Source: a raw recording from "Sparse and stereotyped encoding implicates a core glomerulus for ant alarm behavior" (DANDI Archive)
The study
The authors image odour-evoked calcium in the antennal lobe, the brain's first smell centre, of living clonal raider ants (Ooceraea biroi). They give alarm pheromones, general odorants or paraffin oil (negative control) and ask how alarm pheromones are represented across glomeruli and how alike this is between individuals.

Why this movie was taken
It is one of many recordings, from the general odorant experiment; nobody chose it for what it shows. A 60-day-old adult worker (clonal line B; ie1-DsRed, ObirOrco-QF2, 15xQUAS-GCaMP6s) received 48% 3-hexanone from 2.3 to 7.3 s. GCaMP6s in olfactory sensory neuron axons brightens as calcium rises. Two-photon imaging of the right antennal lobe; up is lateral, right anterior, though the picture may be rotated or mirrored. Left: fluorescence, dim planes brightened. Right: largest dF/F among planes against the first two volumes, black (0% or less) to white (+356%); falls are not shown, and movement or depth drift can cause speckle, patches or bright edges. Both are maximum projections of 8 of 33 planes (35-140 µm deep, 15 µm apart), so depth is lost. Sideways movement was corrected per plane; bleaching was not. 40 volumes, about 1.2 s apart, 0-47.18 s; 0.385 µm per pixel.

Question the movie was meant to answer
Does fluorescence in the antennal lobe change around the 3-hexanone stimulus, and if so where, when and for how long?

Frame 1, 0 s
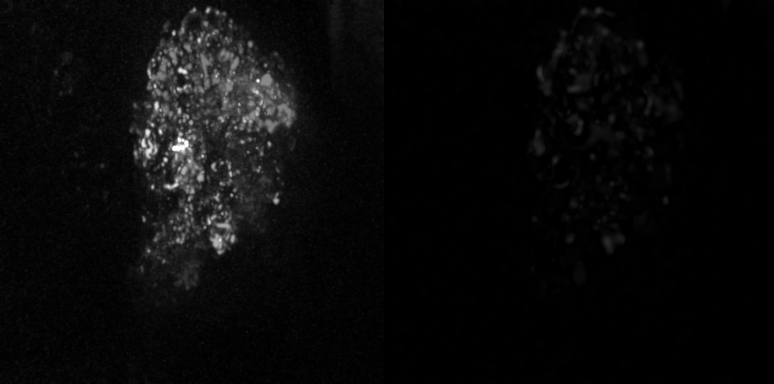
The antennal lobe is resting before odour arrives. Olfactory sensory neurons in the antenna send their axons here, where, as known from other insects, those sharing a receptor generally converge on one glomerulus. In this line Orco drives GCaMP6s, so the signal comes from the axons of neurons using odorant receptors, not from the projection neurons and local interneurons they contact. Clonal raider ants have roughly 500 glomeruli, which gives odours many possible input channels.

When an odorant opens receptor-Orco channels, spikes travel to the axon terminals, calcium enters through voltage-gated channels, and GCaMP6s brightens. 3-Hexanone, a six-carbon ketone, will test which glomerular inputs respond and for how long, within the limits of a slow indicator and 1.2 s volumes.

At present, the labelled axons fill an elongated lobe with packed patches and bright puncta. Brightness differs among them, but this could reflect GCaMP6s amount, axon density, resting calcium or overlap in depth, so it does not mark odour activity. The change map holds only faint patches and curved edges, including a weak pair near the lobe's narrower end. Because this volume helps define the baseline, near-zero change is expected; these traces are probably small movements or noise, though spontaneous firing cannot be excluded.

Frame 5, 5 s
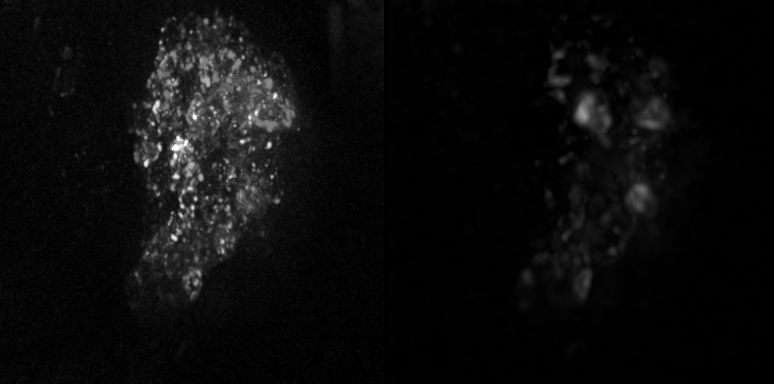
Olfactory sensory neurons tuned to 3-hexanone are now loading their axon terminals with calcium, in a few glomeruli rather than across the lobe. A rounded patch beside the lobe's edge, about midway along it, rises weakly by 4 s. By 5 s it is stronger, and two further compact patches have appeared in the broader half, one of them the brightest. Their glomerulus-like shape, and their rise while much of the lobe stays near baseline, fit input from neurons sharing particular receptors. Overlapping depths mean each patch could hold more than one glomerulus.

Axon spikes take only milliseconds, so the delay after 2.3 s probably reflects odour travel to the antenna, GCaMP6s rise and slow sampling. The staggered start could mean different sensitivities, or just planes scanned at different times.

The narrow-end patch already present at 1 s precedes odour and accompanies a shift of the tissue, so it is probably movement; the weaker patches joining it at 5 s remain uncertain.

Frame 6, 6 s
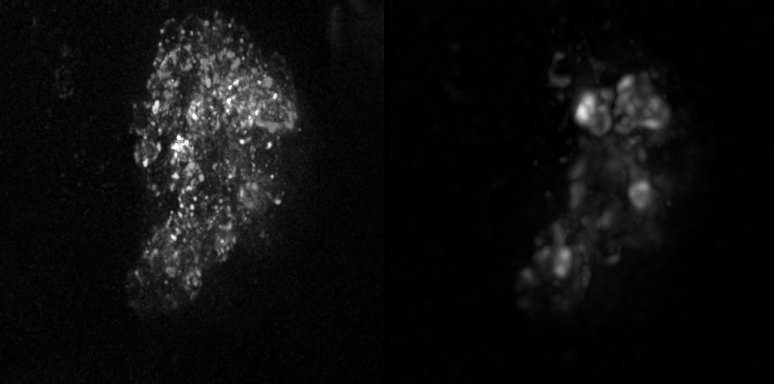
Sensory input is spreading to more glomeruli while 3-hexanone still flows, yet it stays selective. The axon terminals in the strongest broad-half patch have gained more calcium, and the space between it and the other broad-half patch, nearer the lobe's edge, now holds a cluster of responding units. The patch midway along the edge brightens only modestly and looks ring-like. In honeybees, sensory axons end mainly in the glomerular rim, so similar wiring could explain such rings.

A two-part patch has also risen in the narrow end, where the axons are now brighter in the fluorescence too. It lies beside the early patch, which has faded, so this is probably a real odour response, though movement may still contribute.

The late joiners probably carry receptors less sensitive to 3-hexanone, crossing threshold as odour builds up at the antenna. Since GCaMP6s sums calcium slowly, weaker firing could also just take longer to show. Much of the lobe remains near baseline, arguing against general excitation.

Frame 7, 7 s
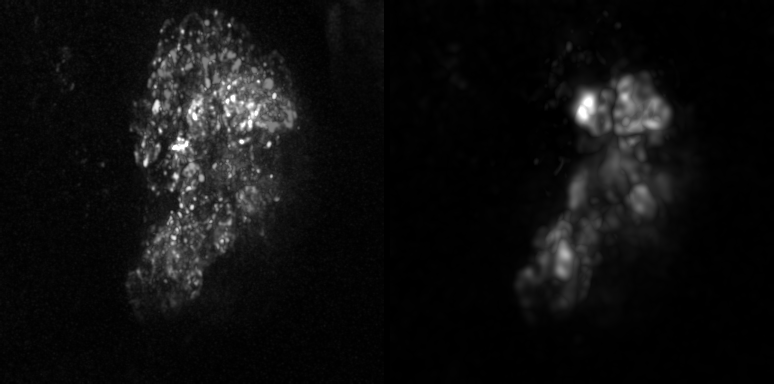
Sensory input is still building as the odour pulse nears its end, mostly by strengthening glomeruli already recruited. Axon terminals in the strongest broad-half patch gain more calcium, both of its parts now near the top of the scale, while the neighbouring cluster fills in more evenly. A thin, weakly responding seam still separates the two groups, probably a boundary between glomerular clusters; in other ants such clusters are served by separate sensory axon tracts.

Weaker input also spreads: an elongated patch midway along the opposite side strengthens, and more small units rise toward the narrow end. The faint glow through the middle could be calcium in axon bundles or scattered light from deeper tissue.

The early edge patch has stopped climbing. Its receptor neurons may be adapting, but its outline also shifted, so a depth change could explain this. The curved traces near the broad tip and low on the edge have faded, as expected of brief movement. Much of the broad end remains near baseline, so the response is still selective.

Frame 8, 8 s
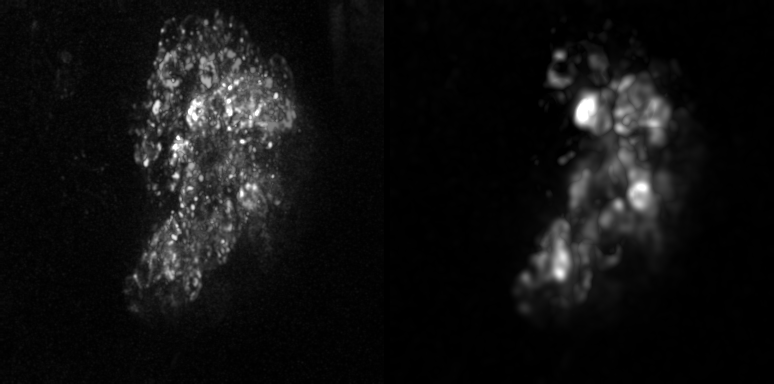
The receptor neuron terminals hold still more calcium, although the 3-hexanone pulse ended at 7.3 s. Odour lingering at the antenna, slow clearing of terminal calcium and the lag of GCaMP6s could each carry the response past the pulse. In the strongest glomerular patch, the two hot parts have merged at the top of the scale. The edge patch has risen sharply, with a brighter rim, so adaptation, suggested at 7 s, now looks unlikely. Small units beside it have also strengthened, as has the narrow-end patch.

The cluster across the seam changes unevenly: some units gain while others dim. Near the broad tip, ring-shaped outlines now appear in both fluorescence and the change map. These could be late input to rim-ending axons, but outlines and puncta also change across the lobe, so a depth shift may have brought different glomeruli into view. The sudden jump in the edge patch may partly share that cause. The isolated sliver and the curved trace on the lower edge are probably movement.

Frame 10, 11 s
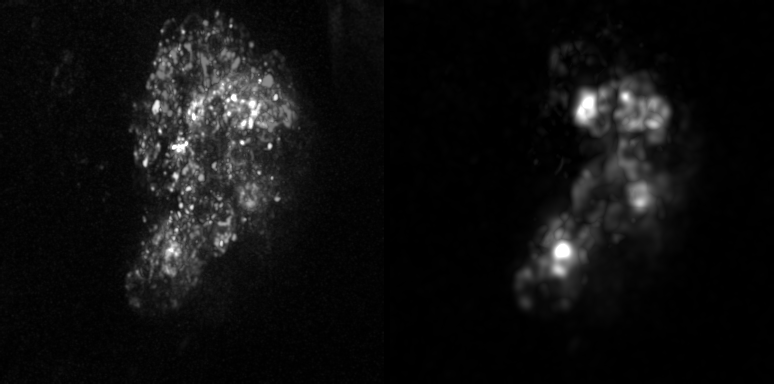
The sensory response is starting to decline, about 3-4 s after the odour ended, but unevenly. Between 8 and 10 s most of the lobe's outlines stay much the same, so the slight dimming in the narrow end and in the small units beside the edge patch probably reflects terminals clearing calcium as their receptor neurons fire less. The ring near the broad tip loses more than half its signal, but its axon outline weakens in the fluorescence too, so that loss is probably a small local shift. The strongest broad-half glomeruli stay near the top of the scale, perhaps because lingering odour still drives their receptors or their calcium load takes longer to clear.

At 11 s the axon outlines and puncta rearrange again, so tissue probably shifted in depth. The edge patch drops, the broad-tip rings nearly vanish, and a compact, very bright spot appears in the narrow end. That spot could be a strongly responding glomerulus brought into view rather than new input. The edge patch's surge at 8 s was therefore probably partly movement, which leaves adaptation there an open question.

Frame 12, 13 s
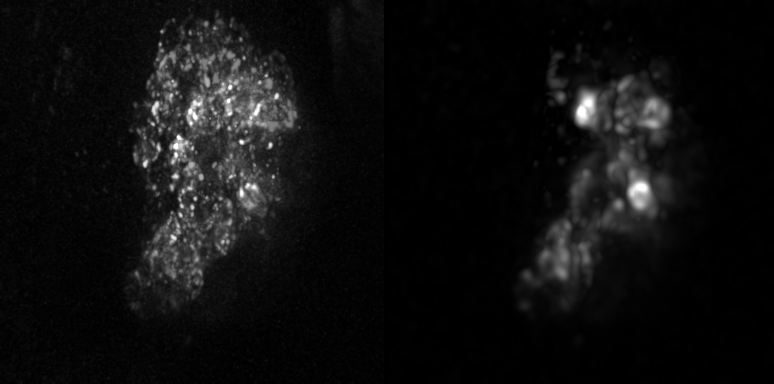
Receptor neuron terminals still hold calcium almost 6 s after the odour ended, with decline mixed with tissue movement. The strongest broad-half patch, its two parts separable again, barely dims through the outline changes, so it is the most dependable evidence of a lasting response. Lingering odour, prolonged firing or slow calcium clearance could sustain it.

From 11 to 12 s most axon outlines hold, yet the narrow-end spot loses much of its signal. Its arrival and loss within about a volume each fit a brief local depth shift better than a burst of odour input, though some calcium clearance may contribute.

By 13 s the puncta rearrange again. The edge patch rebounds with a bright rim, much as at 8 s, while inner units of the cluster across the seam dim and its outermost unit persists. With planes 15 µm apart, small shifts could move glomeruli in and out of view. The edge glomerulus has therefore probably stayed active throughout, making its 11 s drop weak evidence for adaptation.

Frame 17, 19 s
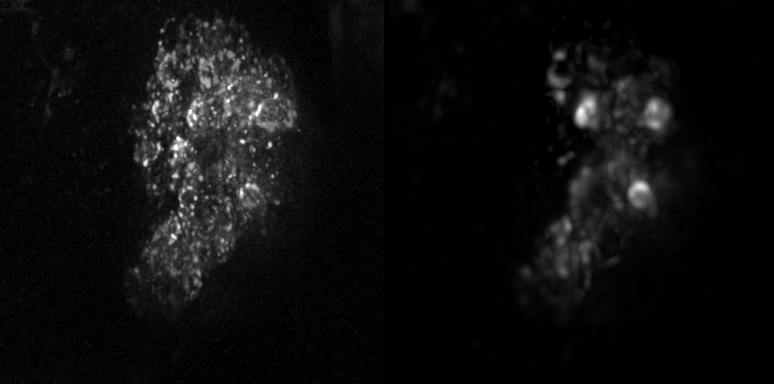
The receptor neuron terminals are slowly losing calcium, yet the main 3-hexanone inputs persist almost 12 s after the odour ended. The strongest broad-half patch dims gradually and its two parts grow more distinct, while the narrow-end units and the inner cluster across the seam fade further. GCaMP6s usually decays within a few seconds, so indicator lag alone is unlikely to explain this. Lingering odour or continued firing probably contributes; bleaching could exaggerate the decline.

The edge glomerulus and its small neighbours alternate, brighter at 13, 16 and 18 s and weaker at 15, 17 and 19 s, as nearby axon outlines also change. Repeated depth movement, perhaps from muscle or haemolymph pumping, explains this better than rhythmic odour input. In its bright views this glomerulus hardly declines, strengthening the case for lasting activity.

The ring near the broad tip strengthens by 19 s, but labelled structures outside the lobe also appear, so tissue drift is likelier than late recruitment.

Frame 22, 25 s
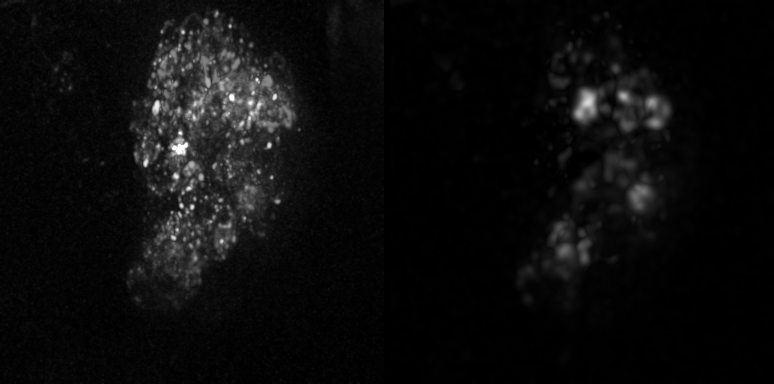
About 18 s after the odour ended, the receptor neuron terminals in the main 3-hexanone glomeruli still hold raised calcium. From 19 to 24 s, the strongest broad-half patch and the outermost unit across the seam each lose about a fifth of their signal, so clearance continues slowly, perhaps against weak firing. The edge glomerulus also stays bright for several volumes, so its earlier alternation was not a steady rhythm, which weakens a rhythmic-pumping explanation.

The broad-tip ring strengthens to 22 s among other sharp outlines, then fades over 23-24 s, and by 25 s puncta rearrange across the lobe. The edge patch drops abruptly while inner units of the cluster across the seam and a narrow-end spot sharpen. Opposite changes within one volume, long after odour, fit a depth shift better than sudden silencing and new input. A clump of axons in mid-lobe brightens but stays near zero in the change map, consistent with tissue moving back toward its baseline depth.

The inner cluster's fading, read at 19 s as calcium loss, was therefore probably partly movement.

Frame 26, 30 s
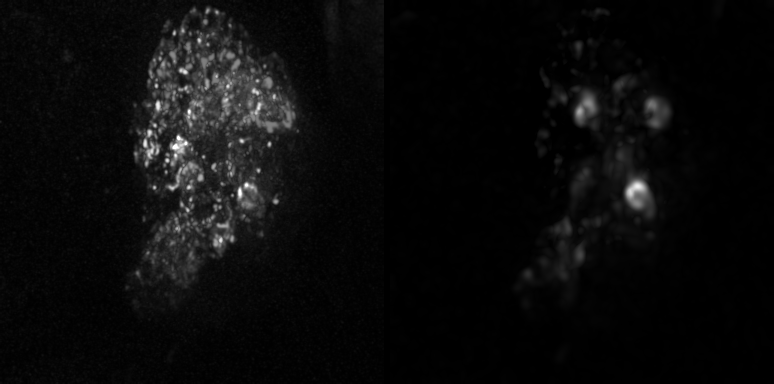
The receptor neuron terminals are losing calcium at different rates, which shows once views with matching axon outlines are compared. The edge glomerulus springs back at 27 s, drops at 28-29 s and returns at 30 s, while the inner cluster across the seam and the narrow-end spot do the opposite. This swapping supports the depth-shift explanation, with tissue moving between two main positions.

Within each position, the strongest broad-half patch and the outermost unit across the seam dim, so terminal calcium is probably falling there. The edge glomerulus barely changes from 27 to 30 s and is now the brightest patch, while some inner units hold up from 25 to 29 s. Bleaching alone should not spare some glomeruli, so their receptor neurons may differ in firing or calcium clearance.

The baseline averages two opening volumes whose axon outlines differ. Around the edge glomerulus the first looks more like the dim 28-29 s views, so the bright views probably exaggerate its calcium rise. Yet it stays above baseline in both positions, over 22 s after odour. The broad-tip ring appears at 27 s but not 30 s, so it remains doubtful.

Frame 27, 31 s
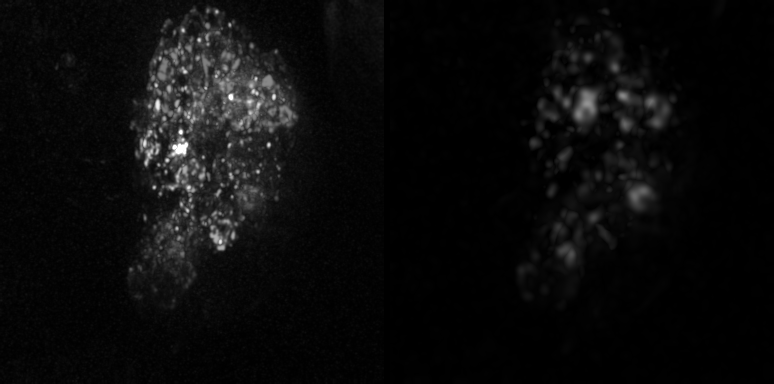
The receptor neuron terminals in the main 3-hexanone glomeruli still hold some calcium almost 24 s after the odour ended, but most of this interval's change is tissue moving. Within one volume the edge glomerulus loses much of its signal and bright rim, while two inner units of the cluster across the seam sharpen. The mid-lobe axon clump also brightens in fluorescence yet barely registers in the change map, as at 25 s, so the lobe has probably swung back toward its baseline depth.

Many small weak spots now dot the lobe, even where odour evoked little. They appear together with rearranged axon puncta, so imperfect realignment explains them better than late, widespread firing.

The strongest broad-half patch, the outermost unit and the edge glomerulus all remain above baseline in this view too, supporting a lasting response, though dimmer than near its peak.

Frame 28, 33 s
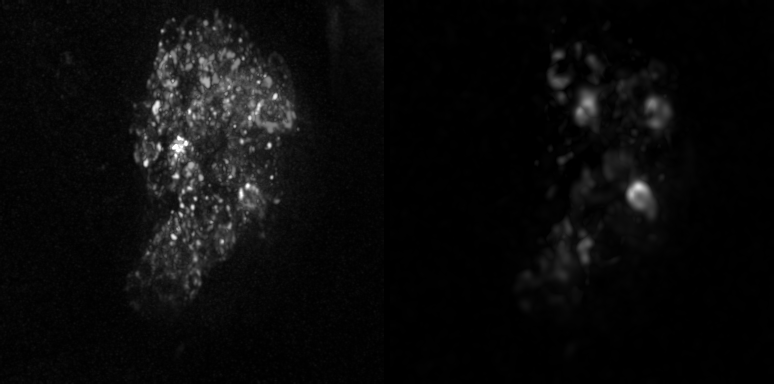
The receptor neuron terminals in the three most persistent glomerular sites still hold raised calcium almost 26 s after the odour ended, while the lobe has swung back to its other depth position. The edge glomerulus regains its bright rim, now also clear in the fluorescence, as the inner units of the cluster across the seam fade and the mid-lobe axon clump loses its sharp outline. With no new odour, this joint reversal fits movement better than renewed firing.

The strongest broad-half patch and the outermost unit change far less through the shift, so they remain the safer evidence of lasting input. The outermost unit and the edge glomerulus both look ring-like, as rim-ending axons would, though a hollow could also come from mismatched depth.

The scattered weak spots of 31 s have largely gone, supporting imperfect realignment as their cause. A partial ring near the broad tip returns with the rearranged outlines, so it still cannot be counted as a late odour response.

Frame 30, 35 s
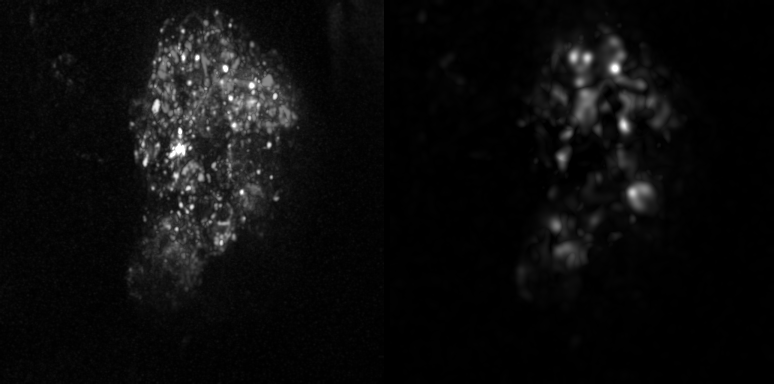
The antennal lobe has moved abruptly, and this hides how the odour response is changing. From 33 to 34 s the receptor neuron terminals in the three persistent sites keep their raised calcium, with little change beyond a fainter broad-tip ring. By 35 s axon outlines rearrange throughout the lobe, the narrow end blurs, and labelled structures appear outside the lobe.

Many hot spots stand out in the broad half, several coinciding with compact puncta newly bright in fluorescence. These spots are smaller than the main responding glomeruli and strengthen together about 28 s after odour ended, so they are probably axon swellings or bundles brought into view, not a second wave of input. The axon outlines closely resemble those at 28-31 s, and several of the same spots were already weakly visible then, so the lobe has probably swung back to that position and a little beyond it.

The edge glomerulus still stands out, rounder but about as bright, so its terminals probably remain loaded. The strongest broad-half patch loses its bright part but becomes broader and more even, while the outermost unit dims and breaks up. These two are less movement-proof than I judged at 33 s, and their changes here cannot be read as calcium gain or clearance.

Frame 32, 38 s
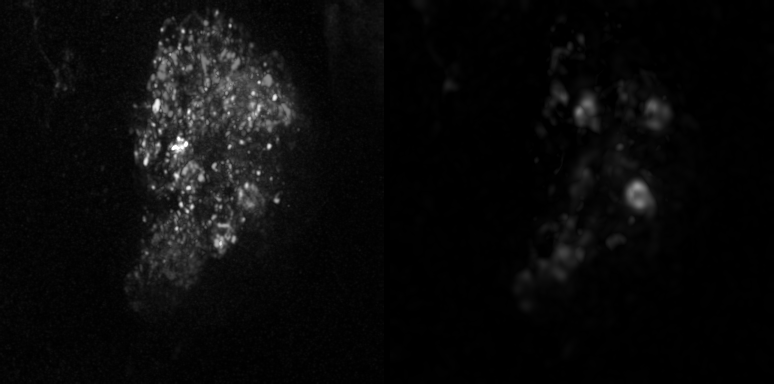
The receptor neuron terminals in the three main 3-hexanone glomerular sites still hold raised calcium about 30 s after the odour ended, and this shows again now that the lobe has returned from its large displacement. At 36 s the displaced view persists: the small hot spots remain, though several near the broad tip weaken, while the edge patch and a narrow-end patch brighten.

By 38 s nearly all those spots have gone within one volume, along with many puncta in the fluorescence. Their joint loss supports displaced axon swellings or bundles rather than a second wave of input. The strongest broad-half patch regains its two parts but shrinks and dims, and the outermost unit and edge glomerulus again look ring-like, as rim-ending axons would. The displaced view had therefore made the broad-half patch look larger, not smaller.

The broad-half patch is now far below its peak, so its terminals have probably cleared much of their calcium, with some contribution from bleaching. The edge glomerulus remains brightest, consistent with slower clearance or continued firing there, although depth mismatch could still inflate it.

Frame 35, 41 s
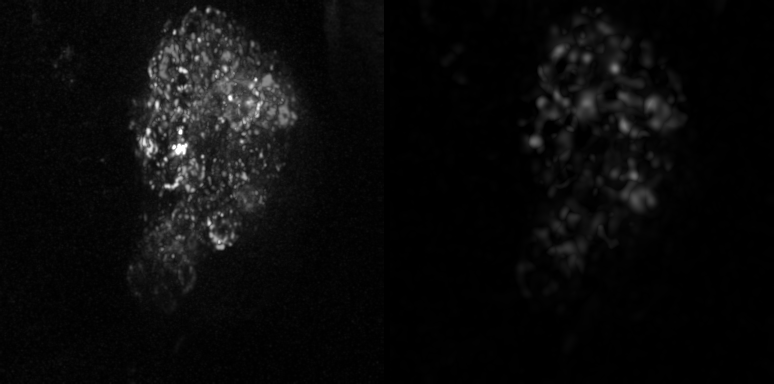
The receptor neuron terminals in the main glomerular sites still hold some raised calcium nearly 34 s after the odour ended, but the lobe is moving again. At 39 s the strongest broad-half patch brightens slightly as the broad-tip ring returns; by 40 s the patch has dimmed and the closed ring is gone. This brief gain alongside changing axon outlines fits a depth shift better than renewed firing.

At 40 s a curved axon strand sharpens near the mid-lobe clump, and the outlines closely resemble the first volume, before odour. This is one of the fairest late comparisons with rest: fluorescence is still clearly higher than then in the edge glomerulus, less so in the broad-half patch, and no higher in the outermost unit, whose raised change-map signal is therefore less secure. By 41 s small spots and streaks cover much of the lobe, as at 31 and 35 s. They probably mark axon swellings and bundles that do not match the averaged baseline.

The edge glomerulus dims from 39 to 41 s, loses its closed ring and is no longer clearly the brightest in the change map. Depth therefore inflated the lead I saw at 38 s, although its fluorescence suggests that calcium clears more slowly there.

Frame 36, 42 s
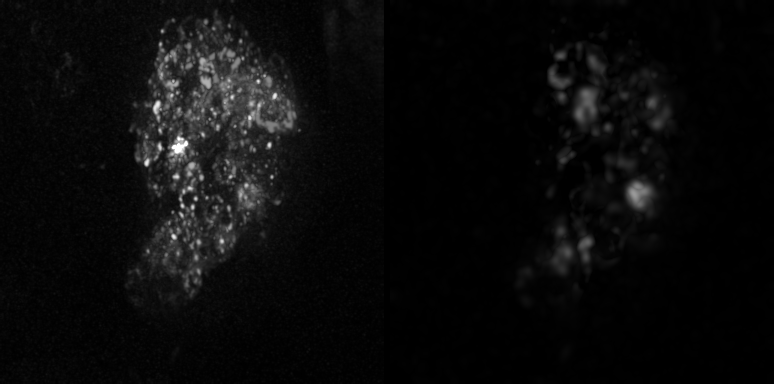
The receptor neuron terminals in the edge glomerulus and the strongest broad-half patch still hold raised calcium almost 35 s after the odour ended, as the lobe swings to a position like that at 1-4 s. The axon outlines change more in this one volume than at any other step so far. The edge glomerulus becomes compact and the brightest site again, and its axons also brighten in the fluorescence. So sudden a recovery, without new odour, means its 41 s fall was mostly movement rather than calcium loss.

The scattered spots largely vanish, as expected of mismatched axon swellings. A beaded axon ring toward the narrow end disappears from the fluorescence but had no matching patch in the change map, so it is probably a glomerulus leaving view, not a response ending.

The broad-half patch gains modestly in the change map but not in fluorescence, again more like movement than firing. The outermost unit weakens even as a bold axon rim appears around it in fluorescence, showing that brighter axons need not mean more calcium. The broad-tip rings return with the new outlines, so they remain doubtful as odour responses.

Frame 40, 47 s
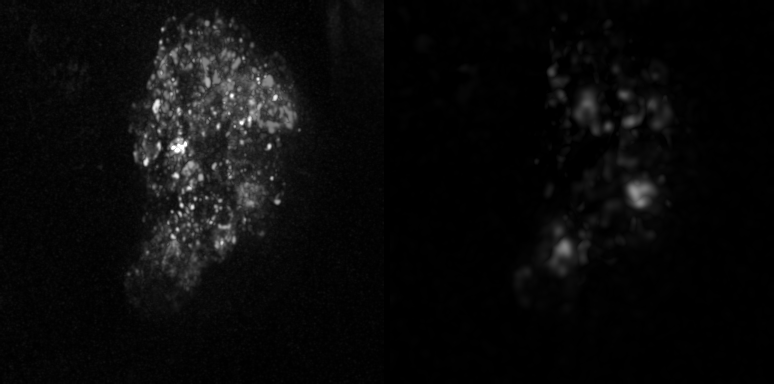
The receptor neuron terminals in the edge glomerulus, and more weakly in the strongest broad-half patch, have not visibly returned to baseline when the recording ends, almost 40 s after the odour. From 42 to 46 s the edge glomerulus regains its bright, lopsided rim in both fluorescence and the change map, while the broad-half patch dims and breaks into smaller units. At 45 s the axon outlines resemble those at 27 s; the edge glomerulus is about as bright as then, whereas the broad-half patch has lost roughly half its signal. Calcium therefore probably clears more slowly, or firing lasts longer, in the edge glomerulus.

By 47 s the edge rim is lost, the broad-half patch regains some signal, and inner units of the cluster across the seam and a narrow-end spot sharpen. This opposite change within one volume repeats the swaps at 25 and 31 s, so it is probably depth movement rather than renewed firing. The broad-tip ring fades in the same volume, keeping it doubtful as a response.

The outermost unit is now only as strong as recent movement-made outlines, so its persistence is uncertain. 3-Hexanone thus evoked a patterned input that rose within seconds and outlasted the pulse, probably through lingering odour, continued firing or slow calcium clearance. Movement and bleaching still prevent a reliable decay time.

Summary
Olfactory sensory neurons carry odour signals from the antenna to glomeruli in the antennal lobe, and GCaMP6s reports calcium in their axons. The lobe was near baseline at 0 s. During 3-hexanone (2.3-7.3 s), terminals in an edge glomerulus began loading calcium at 4 s. Two broad-half sites joined by 5 s, and neighbouring units and the narrow end by 6 s. This pattern fits neurons with particular odorant receptors driving particular glomeruli. The signal peaked at 8 s, just after the pulse, when about two fifths of the projected lobe exceeded 50% dF/F, while much of the broad tip stayed low. In clonal raider ants, 48% 3-hexanone often drives very broad responses in young adults and weaker ones in older adults (PMC11265976).

From 11 s the response declined unevenly. The strongest broad-half patch fell to about half its peak rise by 22-23 s and was weak by 47 s, whereas the edge glomerulus stayed clearly raised. The outermost unit across the seam ended no stronger than movement-made outlines. Depth shifts repeatedly swapped glomeruli in and out of view, most abruptly between 41 and 42 s, so many sudden rises and falls were not changes in firing. Lingering odour, continued firing or slow calcium clearance could sustain the signal.

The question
Yes: fluorescence rises around the stimulus, and this movie answers the question partly. Where and when are fairly clear. Selected sites in the broad half, at the mid-lobe edge and in the narrow end brighten from 4-6 s, strengthen through 7 s and are strong at 8 s. In a second 3-hexanone trial of this ant, the strongest broad-half patch and the edge glomerulus rose again. In its ethylpyrazine trial the broad-half patch showed no comparable response and the edge glomerulus rose less, so the pattern depends on the odour. Exact glomeruli cannot be counted because depths overlap, and shifted outlines may inflate the 8 s pattern.

Duration is only partly clear. The edge signal persists to 47 s, so no return to baseline was recorded there. Movement (25, 31, 35, 42 and 47 s), a baseline averaged from two unlike positions, and bleaching prevent a reliable decay time. The rings near the broad tip come and go with tissue outlines, also in the ethylpyrazine trial, so they are probably movement. No paraffin oil trial was compared.

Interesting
1. Glomeruli retain calcium for different times. In matching views at 27 and 45 s the edge glomerulus barely changed, while the broad-half patch lost about half its signal; the second 3-hexanone trial showed the same contrast. Receptor neurons could differ in odour unbinding, firing or clearance. Confidence is moderate, because depth affects both. Test: image single glomeruli with fine depth steps and a calcium-insensitive reference, alongside antennal recordings and measured odour clearance.

2. Calcium sometimes looked ring-shaped, as in the edge glomerulus and outermost unit at 33 and 38 s. Receptor axons may end mainly in the rim, leaving the core to other neurons. Confidence is low to moderate, since mismatched depth can make hollows. Test: high-resolution stacks with synaptic and projection-neuron labels.

3. The lobe revisited similar depth positions, without a steady rhythm, and had already shifted between 0 and 1 s, before odour. Muscle activity or haemolymph pumping could cause this, perhaps influenced by odour. Confidence is high for movement, low for cause. Test: film the body during imaging and compare odour with paraffin oil trials.

